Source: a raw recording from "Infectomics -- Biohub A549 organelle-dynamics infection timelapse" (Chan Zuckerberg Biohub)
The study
Live A549 human lung adenocarcinoma cells carrying fluorescent reporters are imaged in 3D over time on Mantis, a correlative label-free and light-sheet microscope. The collection follows organelles during infection; with this marker it has 45 dengue fields (five wells) and 9 uninfected control fields (one well).

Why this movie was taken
It is one field of the dengue condition (MOI 5), not chosen for what it shows, so it may be uneventful. Left panel: fluorescence, green = TOMM20 (mitochondria), magenta = pAL40 (viral infection reporter). From general knowledge, not the record, such flavivirus sensors are anchored in the endoplasmic reticulum and move into the nucleus once cut by the viral protease. Right panel: label-free phase of the same field, one plane. 67 frames, 30 min apart, from 4 to 37 h after infection (taking the archive's 'hours post perturbation' as the first frame); 0.227 µm per pixel. Fluorescence is a projection that may miss part of the cells' depth, shown at gamma 0.7 with fixed contrast; the brightest parts can saturate. Bleaching, drift and focus are uncorrected. Fields of one well can overlap.

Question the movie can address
Do reporter location, mitochondria and cell appearance change after dengue virus is added, and if so when and in which cells?

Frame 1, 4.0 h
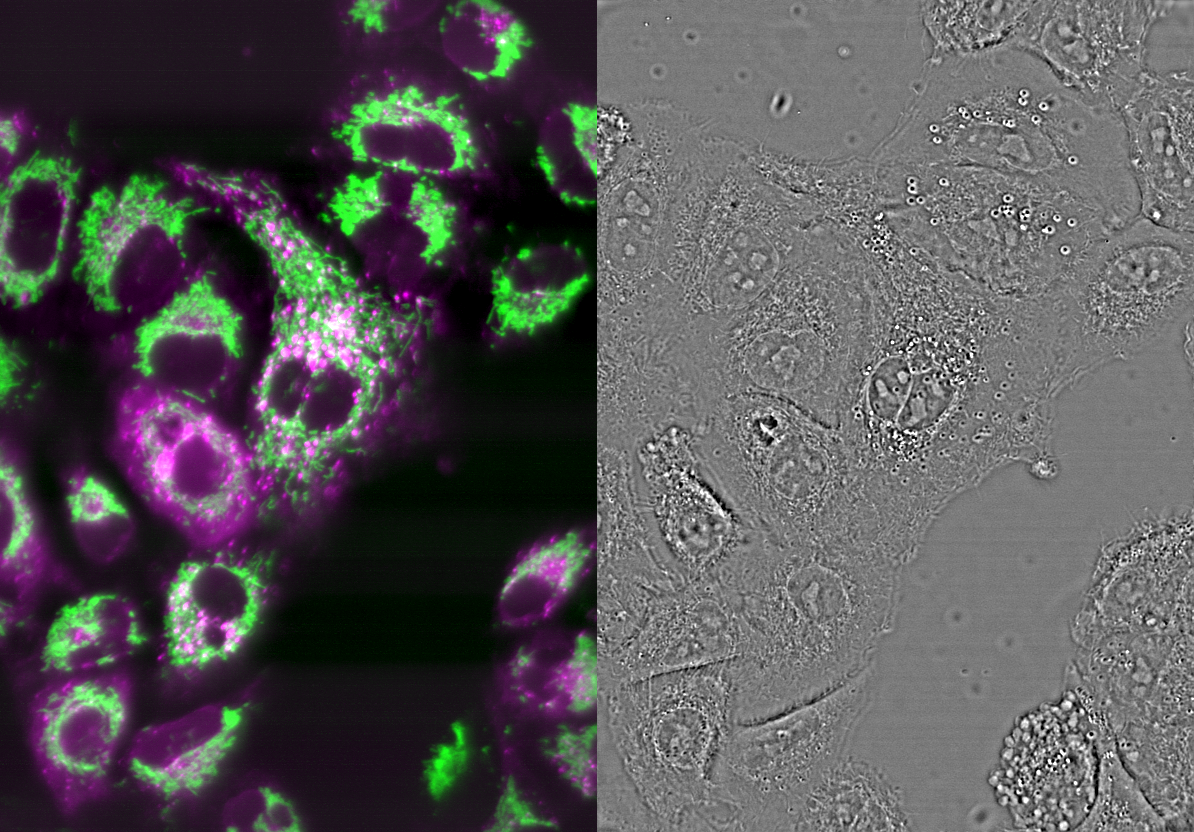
These A549 lung epithelial cells are at a stage when dengue would, from other work, just be completing endocytic entry and beginning translation at the ER. There the viral NS2B-NS3 protease cuts the viral polyprotein, and it should also release an ER-anchored reporter into the nucleus. In other studies dengue also reshapes mitochondria, either elongating or fragmenting them, so TOMM20 on the outer membrane offers a second readout.

Here the reporter shows no clear sign of cleavage: nuclei are darker than the surrounding cytoplasm in nearly every cell. Expression varies widely, from barely detectable to one cell filled with reporter and carrying a dense patch beside its nucleus. That cell's nucleus is somewhat brighter than others, but remains below its cytoplasm, and projected light from above and below could account for it. A large binucleate cell holds many reporter-positive puncta in a region rich in granules in phase, probably lysosomes or other vesicles accumulating the protein, rather than evidence of infection.

Mitochondria form dense perinuclear networks or caps, with separate filaments visible in the spread binucleate cell. Most cells lie flat with intact nuclei and nucleoli; several contain droplet-like vesicles, and one near the island's edge is heavily vacuolated, so some stress or variation already exists at the start.

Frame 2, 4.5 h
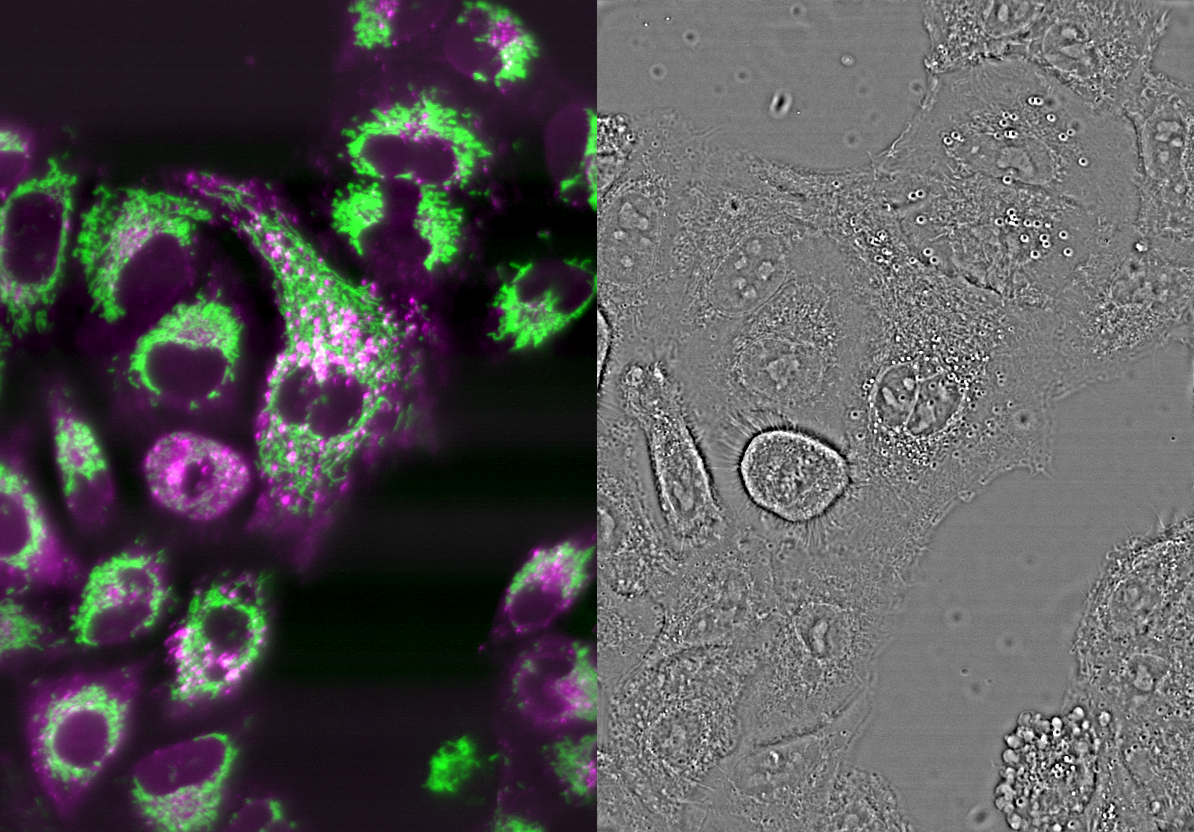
The cell filled with reporter has rounded up within 30 minutes, most likely to enter mitosis. It has pulled in its spread margins, leaving radial retraction fibres attached to the substrate. Its nuclear outline and nucleoli can no longer be made out in phase, and the large oval nuclear void has given way to a small, irregular dark centre, probably condensed chromosomes excluding both markers. Mitochondria and reporter-positive membranes are now scattered through the rounded cytoplasm, as expected when the interphase network is dismantled. Its smooth, unblebbed outline argues against apoptosis, though stress-induced detachment is not excluded until it divides. Reporter mixing in this cell therefore should not be read as viral cleavage.

The narrow cell beside it has lengthened. The heavily vacuolated cell at the edge of the gap draws in only slightly, and its compact mitochondrial clump keeps its size; it may be stressed, but nothing here shows it dying. Elsewhere nuclei remain reporter-poor and mitochondrial networks keep their form, giving no sign yet of protease activity.

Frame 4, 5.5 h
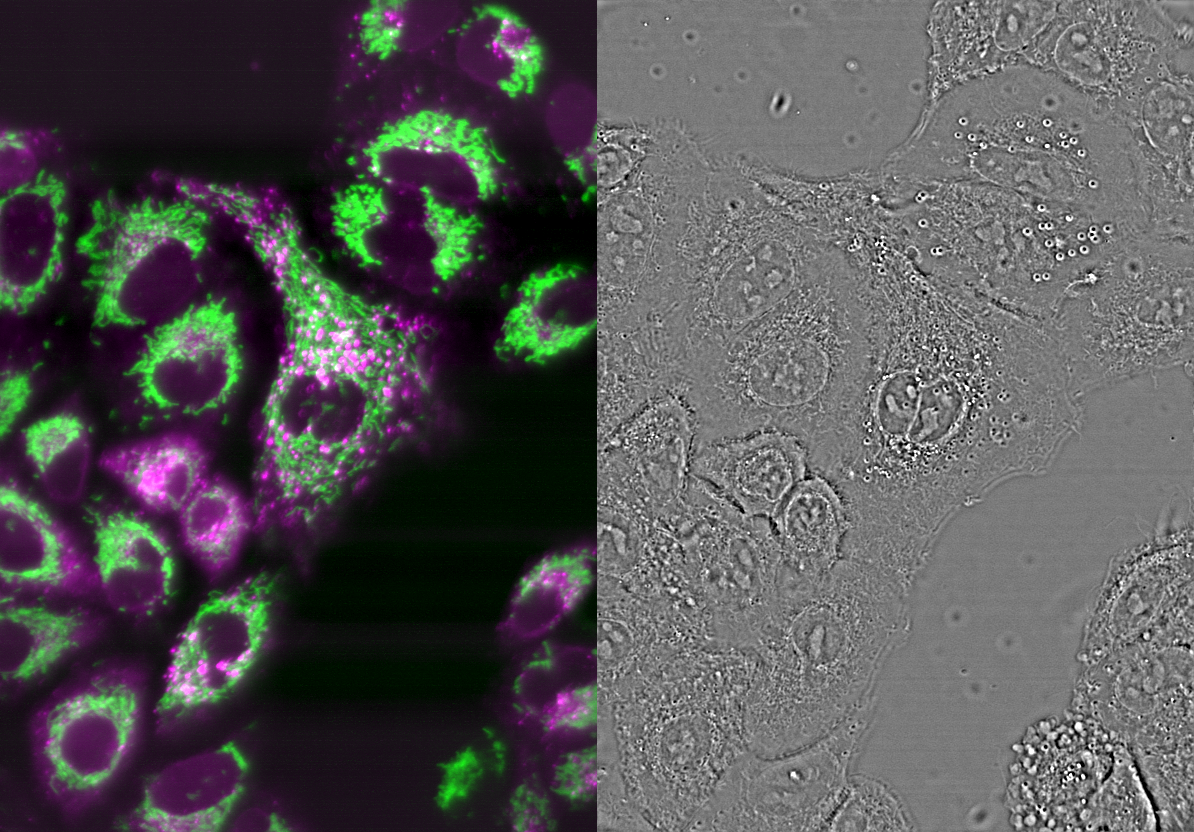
The rounded cell has completed mitosis, confirming the earlier reading and making stress-induced detachment unlikely. Two round daughters had separated within 30 minutes, and by 5.5 h both are flattening, with nuclei and nucleoli visible again in phase. The daughters have inherited the reporter unequally: one holds a dense patch beside its nucleus, much like the mother's, probably because that membrane cluster went mostly to one side. Mitochondria are regathering around both nuclei.

The division also tests the reporter. A cleaved, nucleus-targeted form should be imported as the envelopes reform, yet both new nuclei are dimmer than their cytoplasm, so most of the reporter probably remains membrane-anchored. Neighbouring nuclei also stay reporter-poor, giving no sign of protease activity.

The narrow cell has shortened and broadened, so its lengthening was transient shape change. The vacuolated cell keeps its vesicle-filled body and its mitochondrial clump, so it is not disintegrating.

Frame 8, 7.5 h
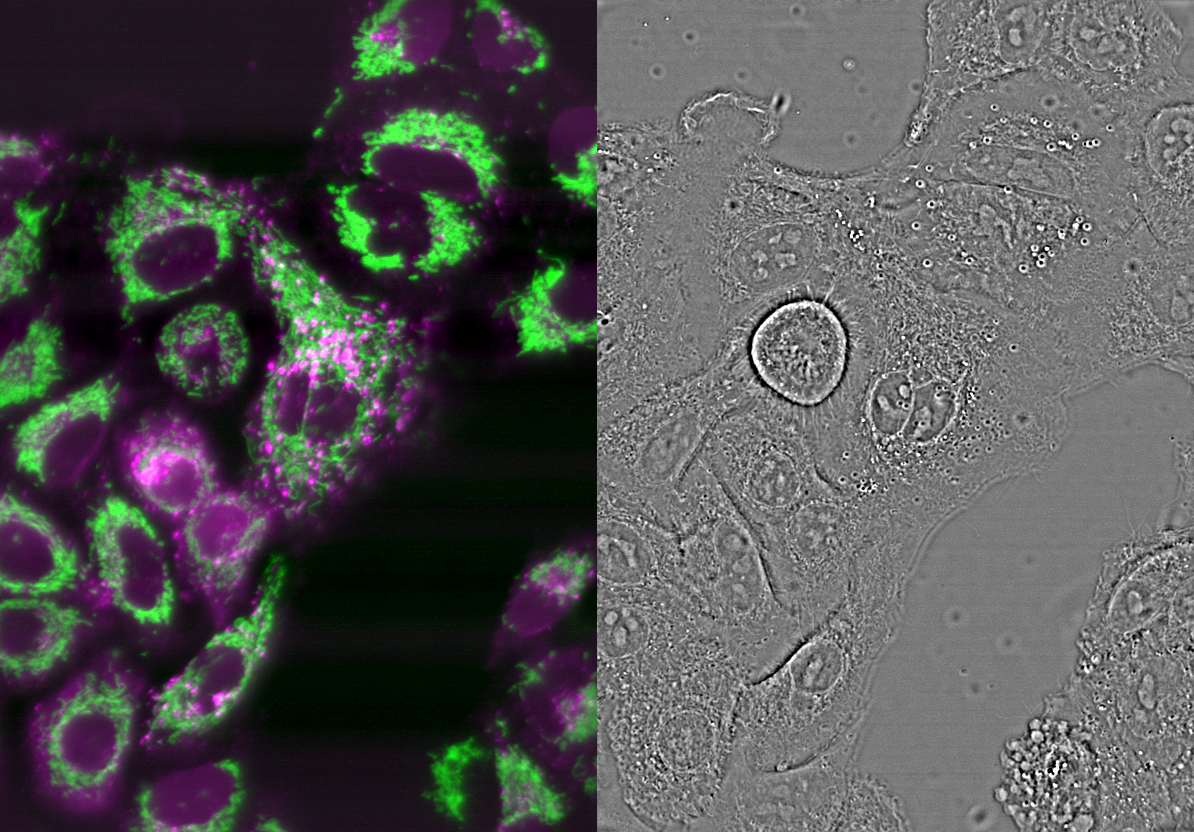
The most informative cells are now the two daughters. As they respread, diffuse reporter builds up in both nuclei, and by 7.5 h one nucleus is filled at least as strongly as its surrounding cytoplasm, so import continues after the envelopes have reformed. Early NS2B-NS3 cleavage would explain this: in other work a similar ER-anchored reporter begins to enter nuclei about 8 h after dengue infection [PMC9640912]. It is not yet proof, because the mother's nucleus was already relatively bright at 4 h, and the strongest expressers among uninfected cells can also show nuclear signal close to their cytoplasmic level. Several weakly expressing cells have a faint diffuse nuclear signal that was present at 5.5 h, so faint nuclear signal alone is not evidence of infection.

A second cell, between these daughters and the upper island, probably enters mitosis. Its mitochondria first spread from a cap into an even ring, then between 7.0 and 7.5 h it rounds abruptly, leaving retraction fibres and scattering short mitochondria. Other networks show no shared remodelling, while the vacuolated cell remains a compact vesicle cluster.

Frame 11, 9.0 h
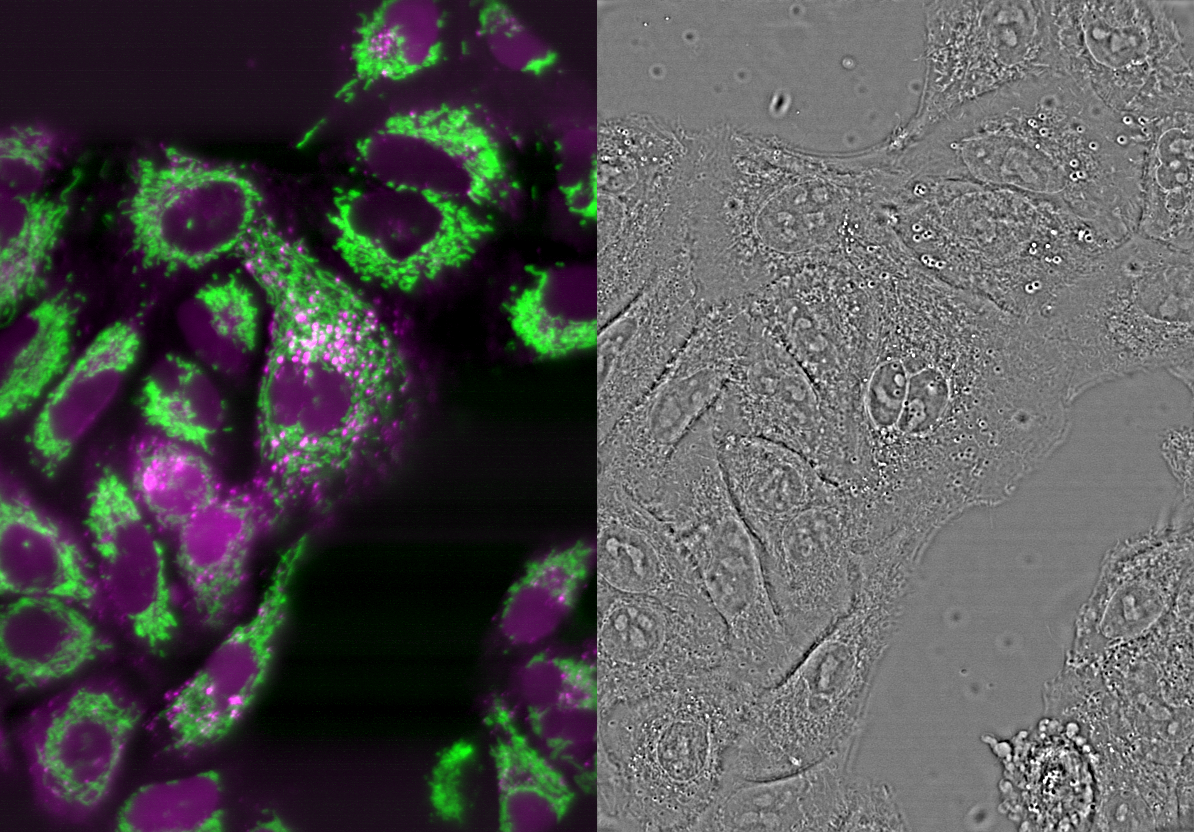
Reporter is now entering nuclei in more cells, and one daughter of the first division shows it most clearly: its nucleus becomes an evenly filled oval brighter than the cytoplasm. Its sister's nucleus also fills, but the dense juxtanuclear patch persists, so much of its reporter probably remains on membranes. Nuclear signal also rises more modestly in the binucleate cell, the narrow cell and several others that have not divided during the movie, so mitosis cannot be the whole cause. Early viral protease activity is now the likeliest cause, since most nuclei in uninfected fields of the same age stay darker than their cytoplasm; release by overexpression could still add to it in the brightest cells.

The second rounded cell divided by 8.0 h, confirming mitosis. Its daughters flatten within the next hour and gather their mitochondria to one side of each nucleus. Other networks remain filamentous or perinuclear, without shared remodelling. The vacuolated cell keeps its size and its mitochondrial clump, so it shows no progress toward death.

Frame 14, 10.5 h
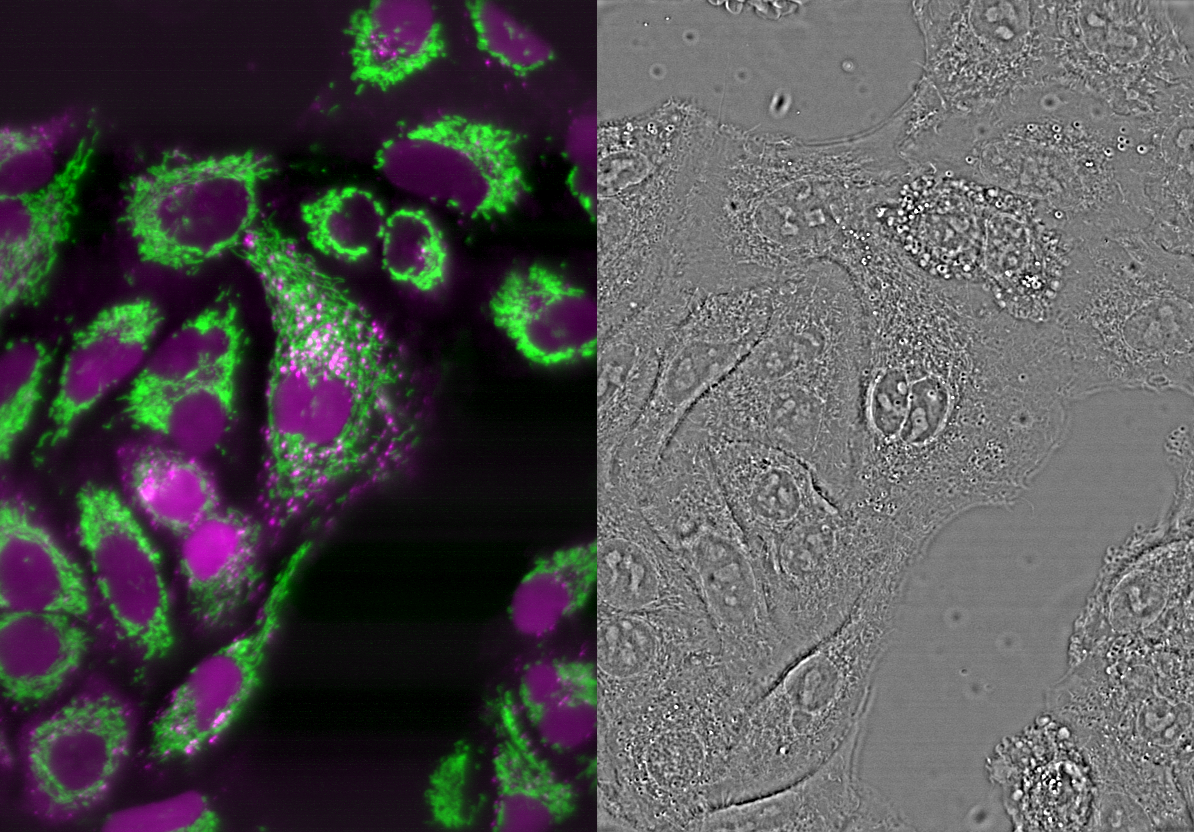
Reporter continues to accumulate in nuclei, and the non-dividing cells now show it clearly. In the binucleate cell, the nuclear region goes from patchy and dim to evenly filled, while the juxtanuclear puncta persist, so this vesicle-bound pool has not visibly emptied. The narrow cell's nucleus also brightens, as do nuclei in the neighbouring lower island. Both daughters of the first division now have strongly filled nuclei, including the one that keeps its dense patch. A spreading, progressive rise fits viral protease releasing reporter, and cells in the uninfected fields do not show it at this age, even after dividing.

The second division's daughters seem to rejoin. The boundary between them, still clear in phase at 9.0 h, is lost by 10.0 h, and one continuous mitochondrial network now links the two nuclei. Cytokinesis has probably regressed, leaving a binucleate cell, though close overlap is not excluded.

A third cell, one of the droplet-bearing pair in the upper island, rounds by 9.5 h, with retraction fibres and a dark centre where chromosomes probably exclude both markers. It divides by 10.0 h, and by 10.5 h the daughters are flattening, with mitochondria ringing nuclei that are still dim. Mitochondria elsewhere show no shared remodelling.

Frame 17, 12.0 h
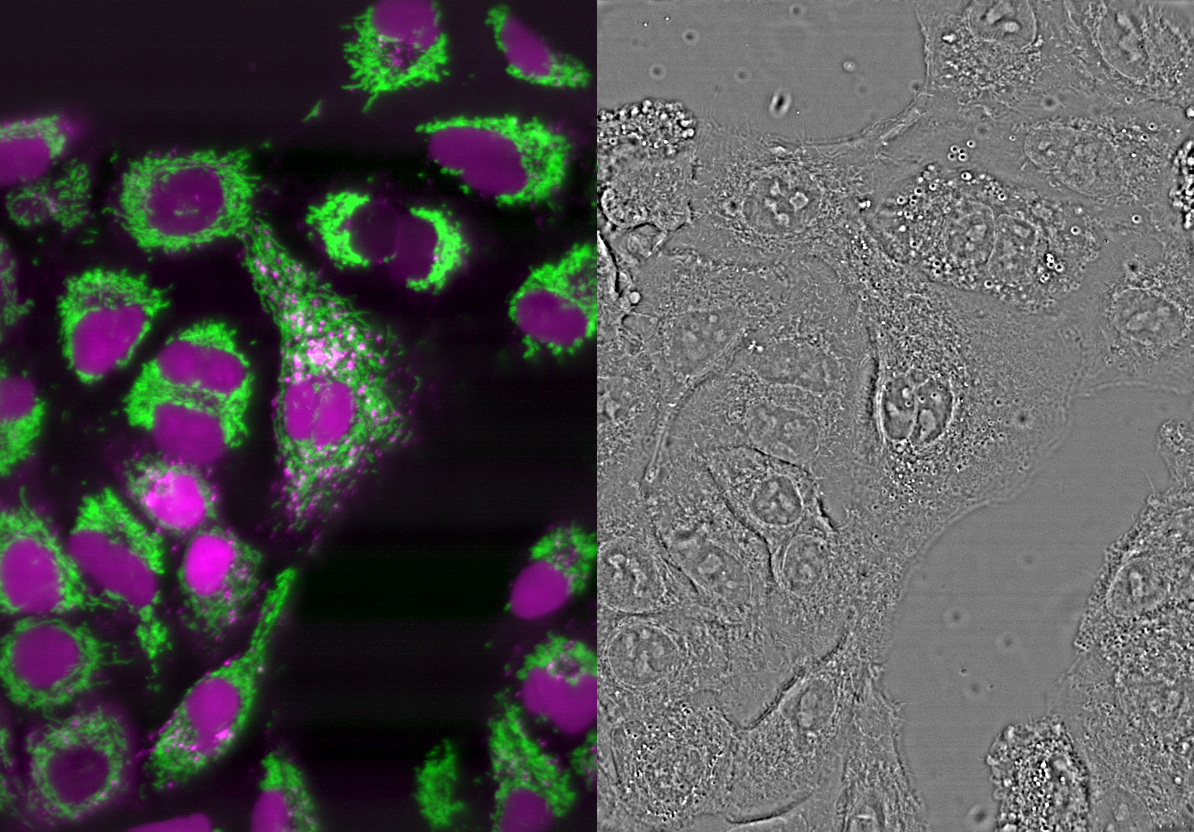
The infection reporter keeps accumulating in nuclei, but unevenly. In the lower-left island several nuclei are now evenly filled, and in the first division's patch-bearing daughter the nucleus increasingly outshines the dense patch, consistent with release from membranes. The binucleate cell's two nuclei stay filled while its puncta persist. By contrast, the large-nucleolus cell above it and the granular cell at the island's bottom keep relatively dim nuclei. Uninfected fields lack this rise, so the differences probably reflect infection timing or expression level.

A cell at the right edge, with a weakly reporter-filled nucleus at 11.0 h, becomes a coarse granular mass by 11.5 h and its nuclear signal vanishes. It is probably the first cell to die here, though it is partly out of view. At the upper-left edge another cell contracts from 11.5 h into a granular mass with droplets or blebs along its margin, near dimmer, clumped mitochondria; stress or early death is possible.

The third division's daughters enlarge and flatten side by side, while their mitochondria shift from rings by 11.0 h into caps on the outer sides of the paired nuclei. This is probably cytoskeletal repositioning after mitosis rather than a viral effect; reporter in these nuclei is smoother but still weak. Other networks remain largely unchanged.

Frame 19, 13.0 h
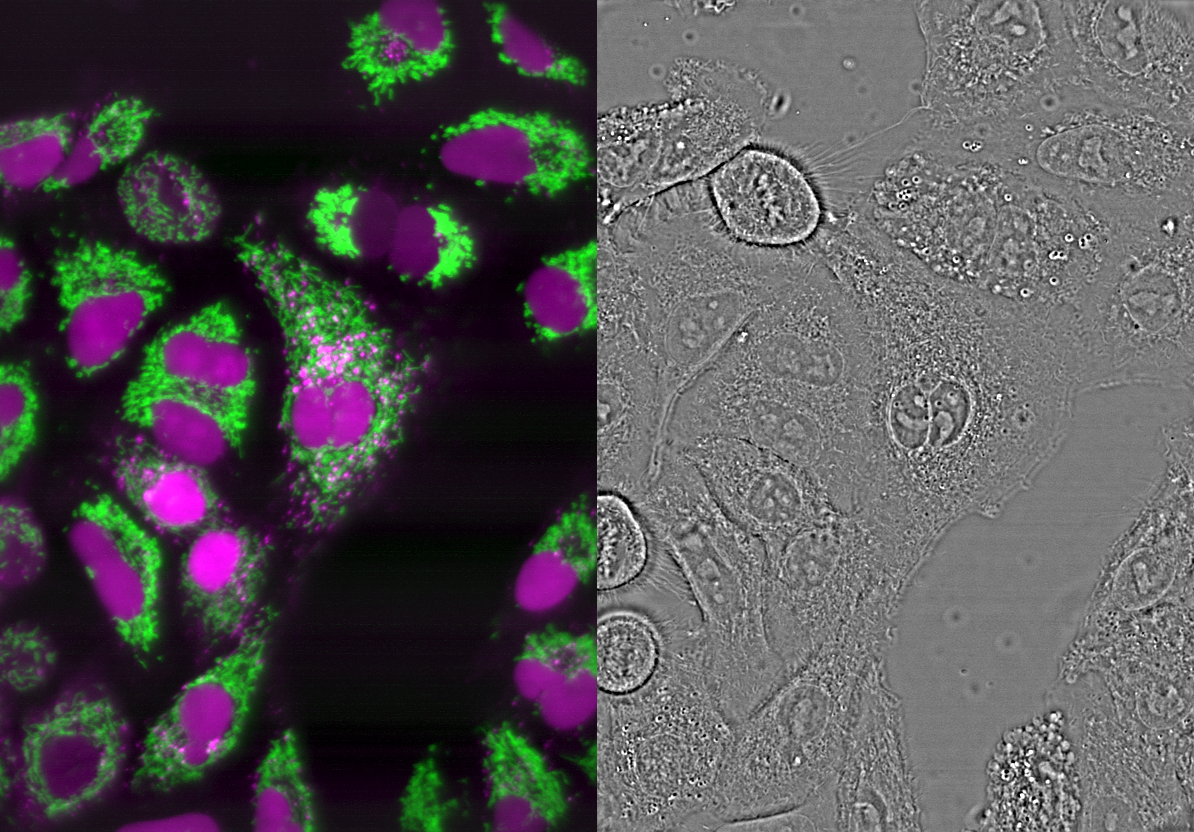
Three cells enter mitosis almost together, including two in the lower-left island whose nuclei had filled with reporter. The large-nucleolus cell starts first: its nuclear outline fades in phase at 12.5 h. By 13.0 h it is round, with retraction fibres and a central irregular bar, probably chromosomes aligning at metaphase. The other two round between 12.5 and 13.0 h and lose their bright nuclear ovals, leaving weak reporter signal throughout the cell. A soluble nuclear pool would disperse this way at envelope breakdown, supporting release from membranes without showing which protease caused it. Their dimmer mitochondria may partly reflect height missed by the projection.

In the first division's patch-bearing daughter, the patch shrinks against an increasingly bright nucleus, consistent with continued release. Interphase mitochondria show no shared remodelling.

At the upper-left edge, the granular mass spreads again, and two reporter-filled nuclei with filamentous mitochondria are now visible there, making the early death I suggested at 12.0 h unlikely.

